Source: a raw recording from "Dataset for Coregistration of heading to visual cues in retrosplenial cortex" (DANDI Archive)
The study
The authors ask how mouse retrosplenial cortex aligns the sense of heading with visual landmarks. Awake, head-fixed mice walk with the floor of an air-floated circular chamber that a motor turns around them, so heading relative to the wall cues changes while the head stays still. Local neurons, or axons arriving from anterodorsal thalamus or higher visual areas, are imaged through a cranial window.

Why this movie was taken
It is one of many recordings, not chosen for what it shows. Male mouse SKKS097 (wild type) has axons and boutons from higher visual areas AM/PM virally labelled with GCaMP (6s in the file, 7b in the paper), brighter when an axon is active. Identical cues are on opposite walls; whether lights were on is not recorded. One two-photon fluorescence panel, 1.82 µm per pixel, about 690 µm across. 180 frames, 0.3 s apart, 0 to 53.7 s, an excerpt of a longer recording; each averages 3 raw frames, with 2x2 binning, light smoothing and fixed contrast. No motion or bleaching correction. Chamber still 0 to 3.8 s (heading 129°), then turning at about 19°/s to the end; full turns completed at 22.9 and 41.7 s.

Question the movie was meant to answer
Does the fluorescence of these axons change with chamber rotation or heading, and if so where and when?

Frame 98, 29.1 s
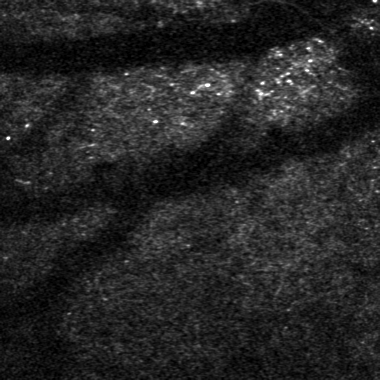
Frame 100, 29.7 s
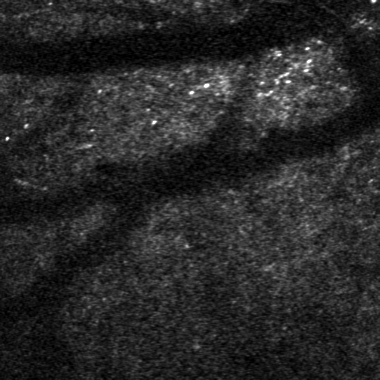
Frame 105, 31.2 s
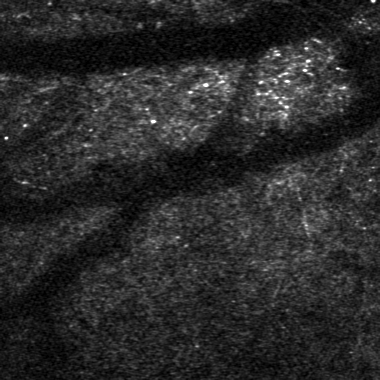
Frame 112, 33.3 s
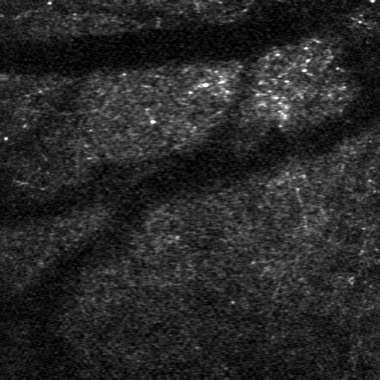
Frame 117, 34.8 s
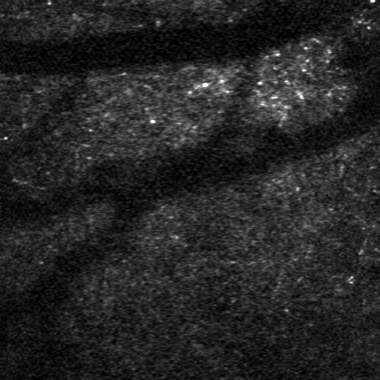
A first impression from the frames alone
The AM/PM input brightens across the field in mid-rotation, with no start of movement to explain it. Shared brightness rises by about 35 to 40% from 28.8 s, plateaus near 31 to 32 s and wanes until about 37 s (notes 11 to 16). Turning had been steady for 25 s. Passing the same headings brought only about 8% in the first turn and 3% in the third, so a fixed heading response is unlikely. The haze rises together with the boutons and the vessel shadows rise much less, so calcium in many axons is the likeliest source. Arousal, a bout of walking, or an internally timed event is a guess. If real, the landmark input would carry a large state signal unrelated to the current view.

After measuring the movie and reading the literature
Visual axons brighten together after brain jolts
Nerve fibres bringing visual signals into a mouse's navigation cortex brightened together for several seconds, once in this movie and just after the brain had visibly shifted, so movement or arousal is a plausible but unproven cause.

The first reader saw axons from visual areas AM and PM brighten across the retrosplenial field in mid-rotation, with no movement to explain it. The brightening is there, once in this movie. After registration boutons rise 35% and haze 14-19% raw from the preceding dip, or 24% and 13-14% from the calmer 12-22.8 s baseline; the quoted 35-40% needs an assumed black level. Of 205 tiles 77% exceed 3 SD. It is not a common gain: of 280 boutons already visible, 94 brightened and 137 dimmed by over 20%, partly through selection bias.

The heading argument holds: at 4 of 4 equivalent views haze changes by under 2%, against 17%. Lights were switched only in rest periods, according to Methods.

The absence of movement holds only for the chamber. From 22.5 s the brain image shifts by about 3 pixels (5-6 um) and briefly leaves the focal plane; displacement peaks again as brightness takes off, then relaxes while it wanes. That displacement reflects body movement is inference, since there is no behaviour trace.

Could the recording alone produce this? Not averaging, binning or excerpting: those cannot create a rise lasting over 6 s, though the clip shows only 53.7 s and hides how often it happens. An uncorrected axial shift could contribute, as PMC7318612 warns. The plane match recovers before the rise, and 68-70% of 391 event boutons are visible at other times against 27% by chance, so focus alone is unlikely but not excluded; dark-feature match is below the median.

Similar rises of at least 10% occur in 3 of 5 other movies, 12 in all, and none in 590, from the same mouse, or 593. The link to displacement is suggestive only. A jolt comes just before 8 of 13 rises (5.8 expected, p=0.13), or 4 of 6 in axon movies (p=0.055); 7 of 18 jolts are followed by a rise. Smoothed motion tracks haze in 4 of 5 other movies, but not in this clip (p=0.23), and the stricter in-plane test gives trends at best. The first jolts here bring dimming.

My best reading is movement- or arousal-linked activation of visual input, about 55%, with focus change (22%) and unrelated shared activity (16%) as rivals. The passages I found in the source paper report tuning, not state. Locomotion effects are known for retrosplenial neurons (PMC7438634) and AM/PM coding (PMC12796763), with mixed sign across higher visual areas (PMC8967903). What is left as new is the pathway, and that is unproven. A calcium-independent red marker with pupil and limb records would settle it.

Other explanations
1) Axial shift or blur as main cause: about 22%, and likely a contributor. For: plane loss at 22.5-27 s, residual 1-2 px offset relaxing in parallel with brightness, new fibres over the upper-right vessel, about 30% of event boutons not seen in the comparison epochs and many earlier ones dimmed, dark-feature match across the rise 0.52 against a median of 0.61 (5-95% 0.47-0.65). Against: plane match recovers before the rise; haze rises on both sides of the vessel; most event boutons are recognisable at other times. PMC7318612 shows that micron shifts can fake bouton signals.
2) Shared activity not tied to movement or to the current view: about 16%. For: 593 has rises of up to 10% with almost no lateral motion, and 5 of 13 rises have no jolt just before them. Against: an overt jolt does precede this event.
3) Heading or cue response: about 4%; absent at 4 of 4 equivalent views.
4) Light leak or lights switching: about 2%. Lights changed only in rest periods and a light blocker was used; vessel-to-haze slope 0.31 in the event and 0.29 afterwards, 0.22 before.
5) Bleaching, saturation, splicing: rejected; saturation at most 0.06% of pixels in sampled frames, and bleaching cannot raise signal.

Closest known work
Nearest: PMC7438634 (opened, passages): RSC neurons are locomotion-modulated in light and dark, more than V1. Same region and kind of effect; local somata, not AM/PM axons. Left as new: a shared rise in AM/PM boutons within RSC, if movement or arousal is its cause.
PMC12796763 (opened, passages): locomotion raises visual-speed tuning in AM and PM (and V1, LGN). Same source areas; cell bodies and tuning, not the shared level of RSC boutons.
PMC8967903 (opened, passages): running effects across higher visual areas are mixed in sign, so a rise in AM/PM input is not a firm prediction.
PMC7318612 (opened, passages): locomotion-linked z-motion alters V1 bouton brightness and distorts running correlations. Same artefact risk; different synapses.
PMC11888233 (opened, passages): says locomotion-tuned boutons in V1 layer 1 had been identified only for the LP pathway. Different target.
PMC7427318 (abstract only): arousal modulates retinal boutons in colliculus. Same kind; different pathway.
PMC10238096 (abstract only): cholinergic and noradrenergic axons track arousal. Not visual axons.

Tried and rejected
Unregistered time course replaced by registered ROIs; the first registration failed on a library argument. Peak-triggered motion responses were not robust, with percentiles scattered. Coincidence in a 6.6 s window was uninformative, chance about 0.5; the narrower count with circular shifts gave p=0.13. Plane matching on dark features is only weakly sensitive but does detect the obvious jolt (minimum 0.37 at frame 84). Heading and opposite-cue recurrence rejected as cause. The 10% and 1.5 px thresholds were chosen after looking at the traces.

